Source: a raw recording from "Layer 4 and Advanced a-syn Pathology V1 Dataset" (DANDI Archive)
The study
Alpha-synuclein preformed fibrils, which seed Lewy-like aggregates, were injected into mouse primary visual cortex (V1). Neuronal calcium was then imaged in vivo, in layer 4 at 3-6 months after injection and, in a different mouse line, at an advanced stage of pathology.

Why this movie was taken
It is one of many recordings, here a spontaneous activity run (not a visual stimulation run) from live Scnn1a-Cre:GCaMP8s mouse 1270, 4 months after injection. The file does not say whether this mouse received fibrils or was a control. Two-photon imaging of GCaMP8s, targeted mainly to layer 4 excitatory neurons; it brightens when they fire and does not label aggregates. Left: fluorescence at fixed contrast. Right: same field, dF/F above each pixel's 30th percentile in this clip, 0% black to +105% white; fine speckle is noise and embossed edges are tissue motion. Imaged at 10 Hz; four raw frames averaged per movie frame (0.4 s), so faster events are blurred. The clip is 600 of 3000 raw frames, 0 to 59.6 s, rigidly aligned, smoothed and downsized. Bleaching is not corrected. Scale not recorded; the view may be rotated or mirrored.

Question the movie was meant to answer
Which cells in this field change in calcium signal during a spontaneous run, when, and how are those changes distributed in space and time?

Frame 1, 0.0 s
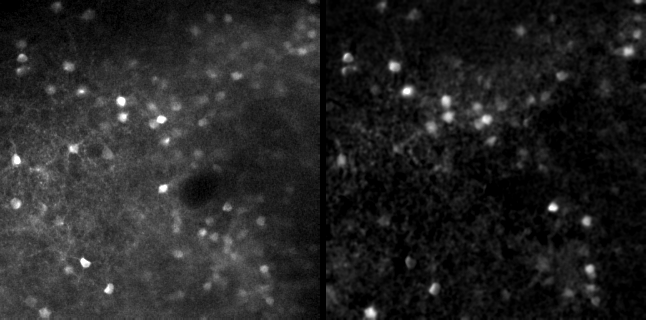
This is a patch of living mouse V1 in which mainly layer 4 excitatory neurons carry GCaMP8s. These cells normally receive thalamic input and pass it through local recurrent connections and up to layer 2/3. When they spike, calcium enters through voltage-gated channels and binds the sensor, which stays bright for longer than the spikes themselves. With no stimulus run, activity should reflect ongoing thalamic and cortical drive and behavioural state. The wider study asks whether seeded alpha-synuclein pathology alters such activity, but this mouse's treatment is unstated and aggregates are unlabelled.

The network is already active as the clip opens, with nearly twenty somata clearly raised. A loose group of neurons above the dark oval, probably a blood vessel lacking sensor, sits above its own baseline, along with scattered cells toward the field's edges. Their calcium could be rising or decaying from earlier firing; one frame cannot say. Resting brightness is a poor guide: the bright soma touching the vessel shows almost no dF/F, so its sensor level or sustained calcium is high, whereas a dimmer neuron on the vessel's other side is strongly elevated. The surrounding neuropil of dendrites and axons is modestly raised, by about 8%, so some shared drive may accompany the firing of individual cells.

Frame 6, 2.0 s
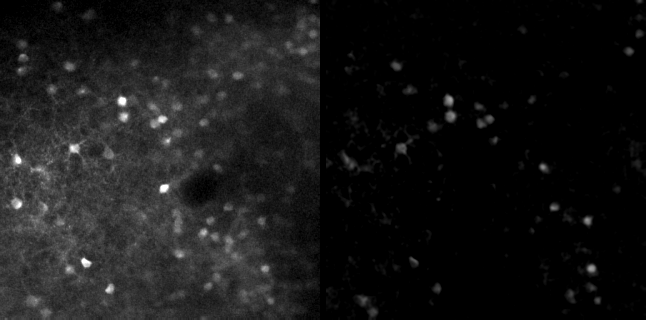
The neurons are firing in separate, staggered bouts rather than as one population event. Directly beside the vessel, on its upper edge, a quiet neuron switches on between 0.4 and 0.8 s, stays elevated to 1.2 s and then fades, as expected when a brief spike burst loads GCaMP8s and calcium is then cleared. The stacked pair at the far edge was decaying from earlier firing, since it is nearly back to baseline by 0.8 s. The neuron at the outer end of the upper group dims, rebrightens at 1.2 s and fades again, probably from a second burst. The central pair remains elevated, suggesting continued spiking. Such differences between neighbours argue against a single shared drive, though local coupling is possible.

At 2.0 s neuropil and most somata drop together, while a neuron and its dendrites stand out. With slight tissue displacement, a focal shift could explain both; neither reduced network input nor dendritic calcium entry is established.

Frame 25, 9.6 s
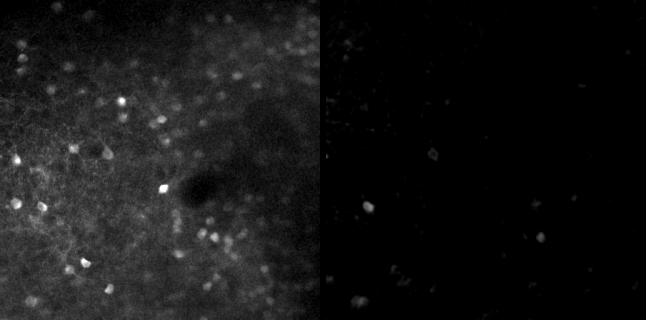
Activity is passing from one small set of neurons to another, over a neuropil signal that comes and goes. Most of the group active at 2.0 s fades within a few seconds. The upper of its two adjacent bright neurons does not simply stay up: it rises again at 3.2 s, 6.8 s and faintly at 8.4 s, falling almost to baseline at 6.0 s, so it probably fires separate bursts. A neuron in the cluster below the vessel rises from about 3.6 s, jumps to its peak at 6.0 s and declines through 9.6 s, as after a strong burst followed by weaker spiking.

Neuropil rises at 3.2-3.6 s, subsides, then rises more widely at 6.0-6.8 s, most clearly on the side away from the vessel, before collapsing by 7.6 s. Scnn1a-Cre should leave most thalamic axons unlabelled, so this probably reflects dendrites, local axons and out-of-focus cells sharing a brief drive.

At 9.6 s the field is quiet except for a neuron near the neuropil-rich edge that was not elevated at 8.4 s. A new burst is likely, but sharper fine processes leave a focal shift possible.

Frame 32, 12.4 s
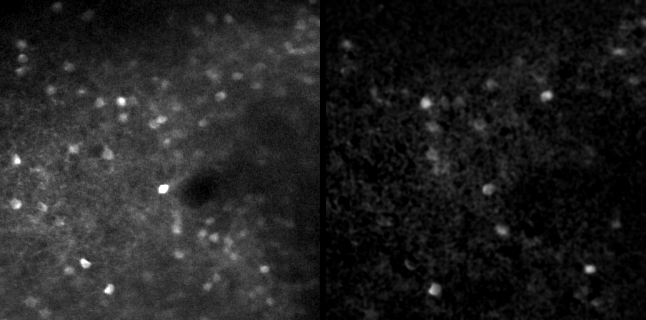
The network moves from near-silence into a modest, shared recruitment, with a few somata leading. Through 10.4 s little is active beyond a brief burst in a neuron at the field's edge. By 11.2 s, widely separated neurons have risen, including one in the upper group and one across the field. Neuropil follows at 11.6 s on the side away from the vessel, then spreads through 12.4 s as about half a dozen somata become clearly active. That is the widest firing since the opening seconds, though fewer cells than were active then. The order suggests a shared drive, perhaps thalamic or state-related, crossing threshold first in some cells and then being amplified by recurrent excitation; in barrel cortex, shared ongoing input to layer 4 depends more on recurrent cortical activity than on thalamus (PMC5027246). Averaging over 0.4 s cannot establish causation here.

The bright soma touching the vessel rises at 11.6 s, with faint processes around it, and stays up: its high resting brightness does not prevent a further calcium response.

The neuron prominent at 9.6 s fades gradually over about two seconds as fine processes blur; either a finished burst or a focal shift would fit. Refocusing may also contribute to the neuropil rise, but less easily to the staggered somatic onsets.

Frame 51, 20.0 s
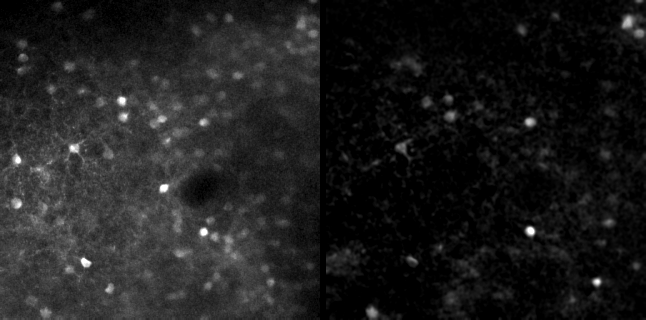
The recruitment breaks up, and activity passes to a different, sparse set of neurons. Neuropil and most somata fall together at 12.8 s, by about 10% across the field, but the neuropil is back above baseline by 14.0 s while most of those somata stay low, so the cells' firing has become uncoupled from the shared signal. The soma touching the vessel fades more slowly, through 14.8 s, and one upper-group neuron dips and then rebrightens to 14.8 s, probably with a second burst.

A neuron above the vessel, only weakly elevated at 14.8 s, reaches the display limit by 15.6 s, stays high through 17.6 s and is still up at 20.0 s. GCaMP8s usually decays in under a second or so, so repeated spiking probably sustains it. A neuron at the upper group's outer end fires at 16.0 s and again at 17.6 s, and is near baseline by 20.0 s. One below the vessel rises only from 18.8 s, while neurons at the lower edge and in the corner beyond the vessel, the latter peaking at 19.2 s, join at about the same time. Neuropil is raised again at 16.8-19.6 s, so weak common input may be present, but the staggered bouts still point mainly to cell-specific drive.

At 20.0 s a neuron's radiating dendrites sharpen, but its modest, uneven dF/F favours a focal shift, with some calcium entry possible.

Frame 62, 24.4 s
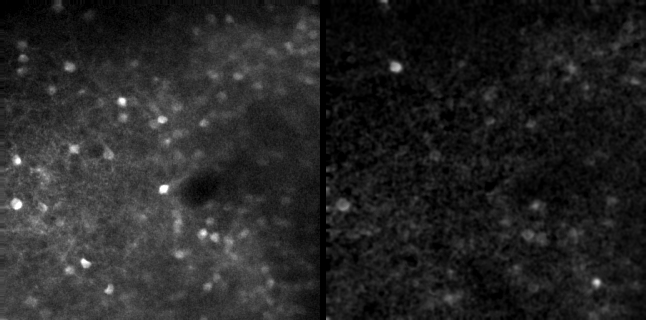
The network falls almost silent, then restarts in a different set of neurons. The neuron below the vessel stays bright through 20.8 s and reaches near baseline by 22.8 s. The upper-group neurons fade too, probably as spiking stops and calcium is cleared.

At 20.8-21.6 s the dendrite-bearing neuron and nearby processes sharpen and brighten while most of the field darkens. A focal shift would produce that, but the neuron's soma keeps filling in and peaks at 22.0 s, as its branches are already fading, so some spiking probably contributes. By 22.4 s the fine processes are nearly gone and the soma has fallen.

A widespread neuropil rise appears from 22.8 s, with edge artefacts showing movement, so weak shared input and refocusing are hard to separate. Somatic firing is clearer by 23.6 s. A round neuron at the edge far from the vessel brightens as a filled soma, then starts to fade, and one beside the vessel's lower edge rises modestly. A distant neuron active at 20.0 s fires again after nearly fading. Another, well above the dendrite-bearing cell, lights up at 24.0 s. Such staggered onsets suggest cell-specific drive over weak common input.

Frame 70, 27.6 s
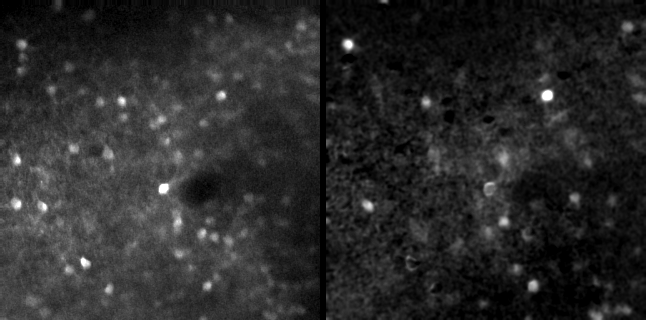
The network builds a new set of active neurons through staggered, mostly sustained bouts. The neuron well above the dendrite-bearing cell fades by 25.6 s, as after a brief burst. The round edge neuron rebrightens at 24.8 s and then falls, while its neighbour switches on at 24.8 s and stays up, so the two share at most part of their drive. The top cell of the stacked group rises from 25.2 s and another upper-group neuron from 26.0 s.

A neuron beyond the vessel's upper side climbs from faint at 25.6 s to the display limit by 27.2 s. This ramp suggests accumulating calcium from repeated spikes, probably under growing excitation. A soma just below the vessel-touching cell switches on at 24.8 s, stays up and then peaks at 27.2 s.

By 27.6 s neuropil near the vessel rises too, on top of a field-wide level about 8-10% above baseline since 24.4 s, so weak shared input may be joining. However, fine processes blur, several somata drop below baseline, and the vessel-touching soma shows only a bright rim, which movement or the start of a response could produce. A focal shift could contribute to the neuropil change but not easily to the isolated, filled somata.

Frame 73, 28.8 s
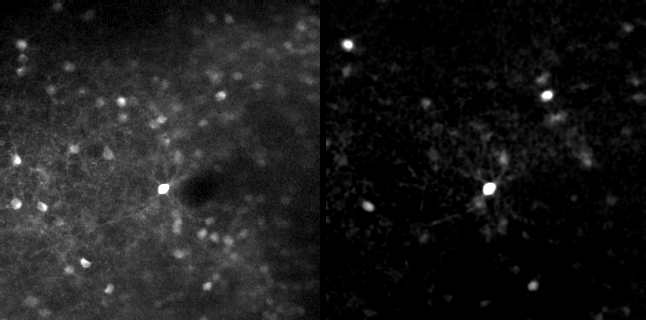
The network reaches its broadest recruitment so far and then quiets, as the neuron touching the vessel fires strongly. At 28.0 s about twenty somata are clearly active and neuropil peaks about 14% above baseline, most strongly above the vessel, which suggests a shared drive amplified by local excitation. The vessel-touching soma fills in at 28.0 s, after its bright rim at 27.6 s, reaches the display limit throughout by 28.4 s and stays there at 28.8 s, so it probably fires a sustained spike burst. A rim-first onset fits cytosolic GCaMP brightening around a dimmer nucleus.

By 28.8 s its radiating dendrites and a long thin process stand out, as if backpropagating spikes were carrying calcium entry into them. However, fine processes elsewhere sharpen too as neuropil darkens, so refocusing probably contributes. It explains the soma less well, because the soma rose before the sharpening.

Neuropil is back at baseline by 28.8 s and most of the recruited somata have dropped with it, so any shared drive was brief. The neuron beyond the vessel and the top stacked cell stay bright, probably through continued spiking. The soma below the vessel-touching cell fades, and a neuron near the stack rises only for 28.0-28.4 s.

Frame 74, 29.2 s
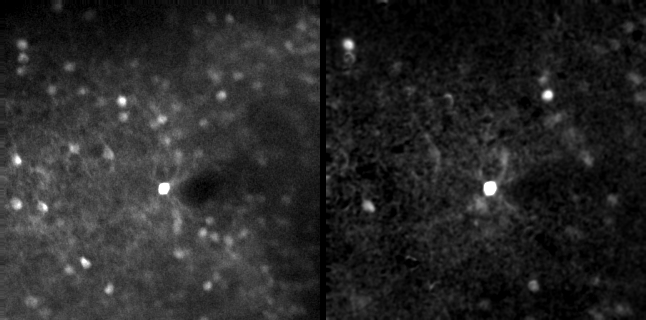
The neuron touching the vessel keeps its calcium high while the tissue around it shifts. Its soma is still at the display limit at 29.2 s, about 0.8 s after reaching it. Continued spiking probably sustains this, though saturation hides whether calcium is still climbing or has begun to fall.

Its long thin process and most of its fine radiating dendrites fade within one frame, while a thicker curved process beside the vessel becomes more continuous. Thin dendrites can clear calcium faster than the soma, but another process, near a different neuron, appears at the same moment, and crescent and ring edges mark other cells. A shift in focus or position therefore fits better, which weakens the case for backpropagating spikes at 28.8 s.

Neuropil rebounds by about 10% across the whole field in this one frame, and most quiet somata brighten by a similar fraction. V1 neuropil is known to fluctuate coherently over at least 200 micrometres (PMC5519560), so renewed shared input is possible, but with the tissue shifting, refocusing is as likely. The neuron beyond the vessel and the top stacked cell remain bright, consistent with continued firing, while the cell near the far lower edge dims.

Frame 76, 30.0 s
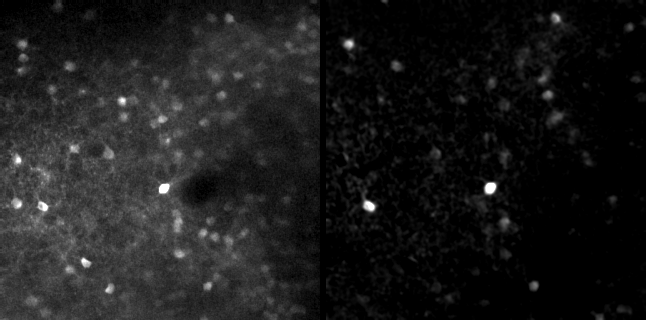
The neurons keep firing in separate bouts while the neuropil around them sinks back to baseline. Near the stacked cells, one neuron switches on at 29.6 s and has largely faded by 30.0 s, as after a brief spike burst. Near the edge far from the vessel, another dims at 29.6 s, then reaches the display limit at 30.0 s, while its immediate neighbour shows no matching rise. That favours a new burst driven by cell-specific input. Its soma now shows a dark centre, probably the nucleus, and nearby texture sharpens, so refocusing may add to the increase.

The neuron beyond the vessel fades steadily, probably as spiking stops, while one at the field's upper edge rises. The vessel-touching soma remains saturated, but its surrounding processes are nearly gone. Neuropil sinks first on the vessel side, then more widely, so the field-wide rise at 29.2 s was brief and did not grow into shared recruitment; focus could still contribute to its loss.

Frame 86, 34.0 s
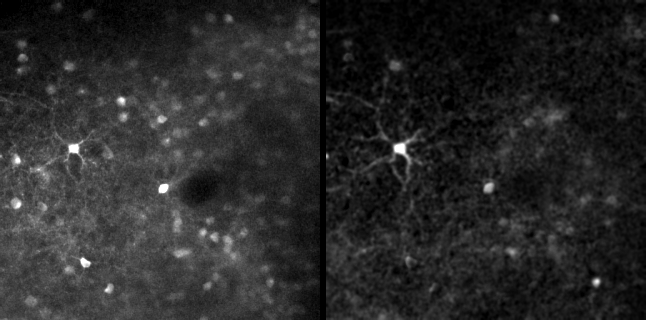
The network falls almost silent, then one neuron fires strongly and calcium rises through its dendritic tree. By 31.2 s neuropil is about 16% below baseline everywhere in the field and nearly all quiet somata sit below theirs, the deepest lull yet; withdrawal of shared activity would do this, though a change so uniform could be partly optical. The edge neuron that peaked at 30.0 s has nearly decayed, as after a finished burst, and the neuron beyond the vessel fades too. The vessel-touching soma stays high through 33.2 s and is clearly lower at 34.0 s, so its probably repeated spiking has slowed or stopped.

The dendrite-bearing neuron appears faintly at 32.8 s and its branches dim at 33.2-33.6 s, when displaced edges on other cells point to a focal shift. By 34.0 s its soma reaches the display limit and its dendrites brighten far more than neighbouring processes. A real spike burst is therefore likely, with backpropagating spikes, synaptic input or both driving dendritic calcium entry; refocusing may still help reveal the branches.

Neuropil begins to recover at 31.6 s and stands about 11% above baseline by 34.0 s, when a distant neuron toward the lower edge switches on. Shared drive may be returning, though few somata follow it and refocusing could also lift the neuropil.

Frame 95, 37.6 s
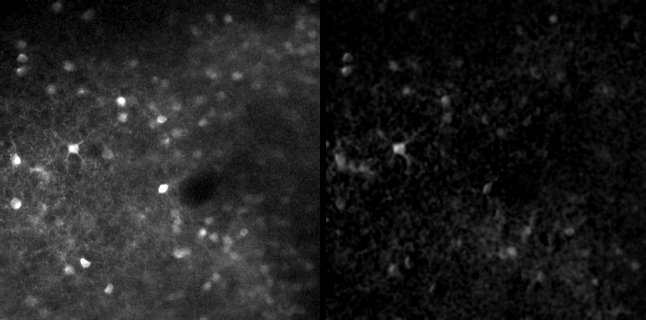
The dendrite-bearing neuron ends its burst, while a broad but mostly weak activation rises and fades around it. Its branches are almost gone by 34.4 s while the soma is still bright; the soma then declines through 36.0 s. Thin dendrites can clear calcium faster than the soma because they have more membrane per volume, but so abrupt a loss, with neuropil dimming too, suggests a focal shift contributed. The soma and dendrite stubs return at 36.4 s and again at 37.6 s, the second time as neuropil dims and crescent edges mark other cells, so small further bursts and refocusing are hard to separate.

The vessel-touching soma decays slowly to a faint rim, as if spiking tapers off. The neuron well above the dendrite-bearing cell switches on by 34.8-35.2 s, stays up to 36.8 s and is nearly at baseline by 37.6 s, probably after repeated spiking. A neuron below the vessel stays moderately elevated from the start of this period to about 37 s. Neuropil stands about 13% above baseline at 35.2 s, close to its highest level, most clearly above and below the vessel, and about a dozen somata rise with it, most of them weakly. Shared drive was therefore probably widespread but raised most cells only slightly. A tangled patch near the far edge brightens from 36.4 s; local dendritic activity or refocusing could explain it.

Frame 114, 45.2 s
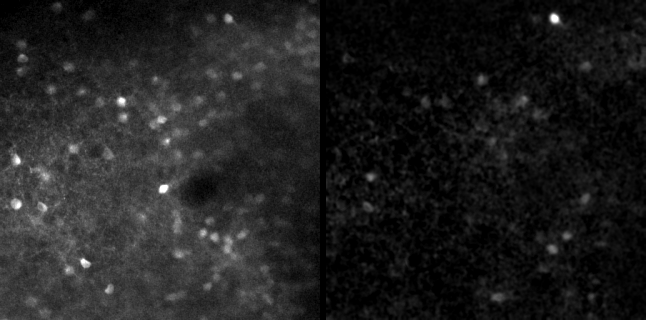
The network keeps handing activity between small sets of neurons, without broad somatic recruitment. The round neuron at the edge far from the vessel rises to an intermediate level at 39-40 s, holds it to 42.4 s, jumps near the display limit at 42.8 s and is close to baseline by 43.6 s. Repeated spiking probably held the plateau and a final burst produced the peak; spiking must then have largely stopped for GCaMP8s to decay this quickly. Its immediate neighbour stays weak, supporting cell-specific drive.

Another neuron nearby builds from 41.6 s and peaks at 44.4 s. Below the vessel one neuron is active from 39.6-40.4 s and others join from 42.0 s, weakening by 45.2 s, so they may share local input. At the field's upper edge, a neuron goes from a faint rim at 44.4 s to the display limit at 44.8 s, a strong new burst.

Neuropil rises over much of the field at 39.2-40.4 s, with a brighter patch beyond the vessel, again more weakly at 41.6-42.0 s, and falls below baseline at 42.4 s. The same thin processes appear at 38.8 and 42.8 s, both times amid dark neuropil, suggesting the tissue may return to one focal plane; this leaves room for movement in the neuropil changes.

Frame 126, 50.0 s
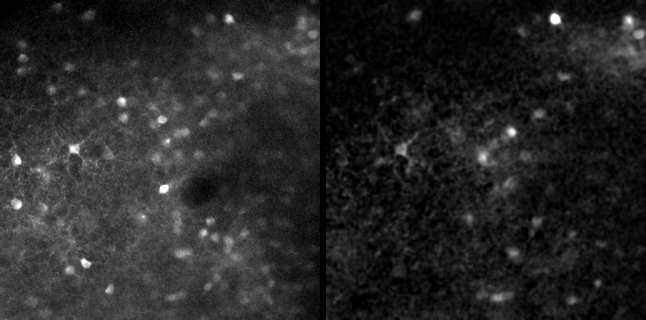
The network keeps firing in small sets, then recruits a compact local group at one corner. The neuron at the upper edge declines from the display limit at 45.2 s to about half of it at 46.4 s, then climbs back by 47.2 s and stays there to 50.0 s. One burst therefore decays before a second, sustained bout begins, although saturation hides the rate of the latter. By contrast, the neuron just above the dendrite-bearing cell, at the upper group's outer end, is active from 46.4 to 47.6 s and nearly gone by 48.4 s, as after a brief burst.

Neuropil above the vessel rises by 46.8 s and collapses by 48.4 s; crescent edges on the vessel-touching soma show that movement contributes. A neuron in this area nonetheless climbs from 46.8 s and stays bright through the collapse, so its firing outlasts any shared drive. A neighbour nearer the vessel strengthens from 49.6 s.

In the corner beyond the vessel, where a neuron also fired at 19.2 s, somata and neuropil rise together from 49.2 s, most clearly by 50.0 s. This confined patch suggests common local input or recurrent excitation. The dendrite-bearing neuron's branches reappear with modest dF/F, so refocusing and calcium entry remain hard to separate.

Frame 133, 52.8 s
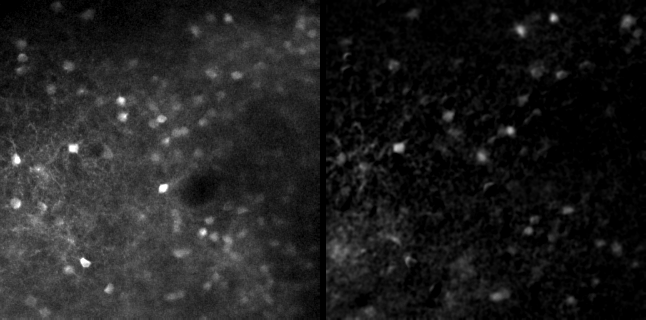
The dendrite-bearing neuron fires another strong burst while two local patches of activity rise and fade elsewhere. At 50.4 s its soma jumps to the display limit and its branches brighten far beyond nearby processes, so the weak signal at 50.0 s may include the burst's onset. Most branches are dim by 50.8 s, yet the soma stays bright to 52.4 s and is at about half the limit by 52.8 s. This repeats the 34.0 s sequence, and here the branches fade while neuropil elsewhere is still rising, which supports brief dendritic calcium entry cleared faster than in the soma, though a focal shift could still hasten their loss.

In the corner patch the neuropil fades from 50.4 s, but its two brightest somata stay up to 51.6 s, so their firing outlasts it. Neuropil around the two active neurons above the vessel builds to 51.2 s as neighbouring somata rise weakly, then collapses by 52.0 s, consistent with brief local input or recurrent excitation. Those two neurons outlast it but decline.

The upper-edge neuron weakens from 52.0 s, probably as spiking slows, and a nearby neuron switches on at 52.8 s. Neuropil in the far lower corner also rises, but crescent edges and sharper processes suggest movement contributes.

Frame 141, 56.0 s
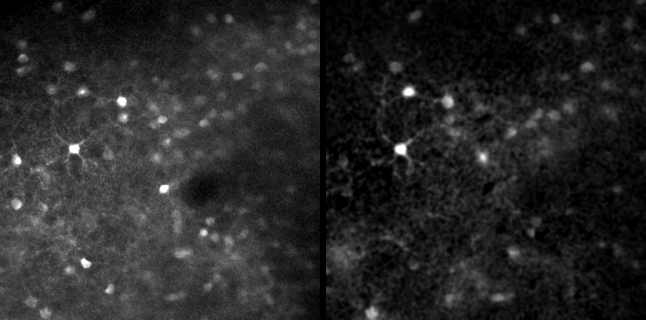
The dendrite-bearing neuron fires again as neighbours join it. Its soma fades through 54.0 s, then jumps at 54.8 s with its branches. By 55.2 s the branches are almost gone and the soma has dropped by about a third, while neuropil is still raised; the soma falls further at 55.6 s and reaches the display limit with branches again at 56.0 s. Two bursts with dendritic calcium entry explain this best. Neuropil also collapses at 55.6 s and returns at 56.0 s, so a focal shift may have deepened the dip, but it came too late to start it. The neuron above it strengthens from 54.8 s and stays bright through the dip.

The upper cell of the central pair builds by 56.0 s while its lower partner stays weak, again suggesting cell-specific drive. By contrast, a row of somata above the vessel rises together at 54.4 s and weakens by 55.6 s, probably from brief local input or recurrent excitation; one neuron near it rebrightens from 55.6 s. The cell that switched on near the upper edge is almost back to baseline, and another edge neuron near the stacked group peaks at 53.6 s and then decays.

At 53.2 s a different dendritic tree sharpens around weak somatic signal, favouring refocusing there.

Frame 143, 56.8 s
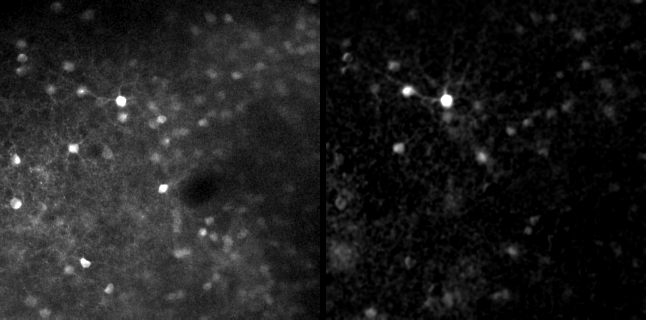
The strongest firing passes from the dendrite-bearing neuron to the upper cell of the central pair. That cell, already building at 56.0 s, brightens through 56.4 s and reaches the display limit as a filled soma at 56.8 s, when fine dendrites radiate from it. Accelerating spikes probably drove the rise, with some calcium entering the dendrites. Neuropil collapses and ring edges mark the stacked cells, however, so refocusing may help reveal these branches. Its lower partner stays weak, again favouring cell-specific drive.

The dendrite-bearing neuron keeps only branch stubs by 56.4 s, and its soma fades steadily to 56.8 s, as expected once a burst stops and calcium is cleared. The neuron above it stays bright, probably still spiking. A process spans the gap between that neuron and the central cell, but this does not show that they are connected.

A neuron at the lower edge fades by 56.8 s, and the somata above the vessel weaken, so the wider local drive seems to be ending.

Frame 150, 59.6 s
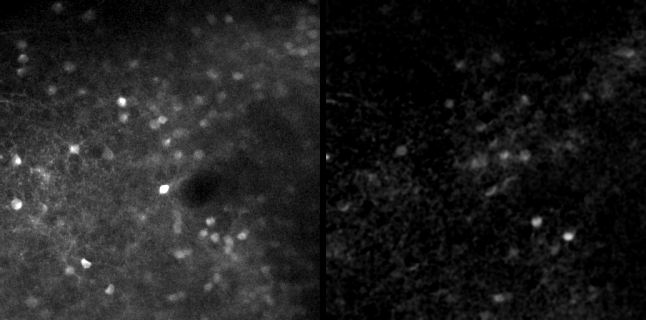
The upper cell of the central pair ends its burst, and firing passes to a pair of neurons below the vessel. Its dendrites dim sharply by 57.2 s while its soma is still at the display limit; faster dendritic clearance could explain this, but neuropil collapses too, so focus may contribute. The soma then declines from 57.6 s to a faint trace by 59.2 s, probably as spiking tapers and calcium is cleared. The neuron above the dendrite-bearing cell fades sooner, and the dendrite-bearing cell weakens as well.

Below the vessel, two neighbouring neurons that are weak at 57.6 s are both bright by 58.0-58.4 s and stay up to 59.6 s. Their near-simultaneous onset suggests shared local input, although one strengthens again at 59.6 s while the other declines, so their later firing is partly independent. Several somata above the vessel rise weakly together from 58.8 s as a previously active cell there fades, consistent with modest local drive. The crescent on the vessel-touching soma marks movement rather than firing. The clip thus ends with activity still sparse and shifting between small groups.

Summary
Layer 4 excitatory neurons, the main labelled population, normally relay thalamic input through recurrent cortical circuits. Their spikes admit calcium, which GCaMP8s reports. In this minute, small, changing sets of neurons fired in staggered bouts. Nearly twenty somata, including an upper group, were active at 0 s and mostly faded over the next few seconds. A modest recruitment, with somata leading neuropil, built from 11.2 to 12.4 s. The broadest came at 28.0 s, with about twenty somata active and neuropil about 14% above baseline; wide rises recurred at 35.2 s and 50.0-51.2 s. Near-silence came at 9-11 s, around 22.4 s and at 31 s. The vessel-touching neuron stayed high from 28.0 to 33.2 s, probably through repeated spiking. The dendrite-bearing neuron fired strongly at 34.0 s, 50.4 s, 54.8 s and 56.0 s, when its branches also brightened. An upper-edge neuron was bright from 44.8 to about 52 s, with a dip at 46.4 s, and a corner patch of somata and neuropil rose at 49.2-50.0 s. Firing then passed to the central pair's upper cell (56.8 s) and two neurons below the vessel (58.0-59.6 s). Neuropil changed largely as one field-wide signal; shared calcium is likely, but focal shifts may have contributed.

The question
The movie answers this partly. It shows clearly that filled somata across the field change at different times, often independently of close neighbours: compare 0, 20.0, 30.0, 50.0 and 59.6 s. Most activity is sparse. Broader or local co-activation appears at 0 s, 11.2-12.4 s, 28.0 s, 35.2 s, in the corner at 49.2-50.0 s, and above the vessel at 51.2 s, 54.4 s and from 58.8 s. About four-fifths of the neuropil's variation is shared across the field, and the unlabelled vessel interior changes by a similar fraction, so out-of-focus light carries part of it. V1 neuropil is known to be coherent over at least 200 micrometres (PMC5519560), but fine-process changes are less certain because focus shifts, as the blurring at 29.2 s shows. Exact onsets and spike counts are lost to averaging and display saturation. One minute cannot establish stable ensembles. Fibril-injected mice have shown more, and more synchronous, spontaneous activity in layer 2/3 of somatosensory cortex (PMC8643497), but with treatment unstated this clip says nothing about alpha-synuclein's effect.

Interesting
First, the dendrite-bearing neuron's branches brighten with its soma at 34.0, 50.4, 54.8 and 56.0 s, and fade sooner; at 50.8 and 55.2 s they fade while neuropil is still raised. Backpropagating spikes or synaptic input, followed by faster dendritic clearance, could explain this. I am moderately confident of calcium entry, but not of its source. Fast volumetric imaging with a calcium-insensitive red label would separate it from refocusing.

Second, somata above the vessel rise together weakly around 51.2 s, at 54.4 s and from 58.8 s. They may share local input or recurrent connections, though movement could contribute; confidence is low to moderate. Motion-corrected correlations over the full recording, with the field-wide neuropil signal removed, then single-cell photostimulation, would test this.

Third, the vessel-touching neuron is bright at rest yet holds a strong response from 28.0 to 33.2 s. High sensor expression, raised resting calcium or unusual excitability are possible. The response is fairly certain, its cause unknown. Calcium lifetime imaging, targeted patch recording and later alpha-synuclein staining would help distinguish these.

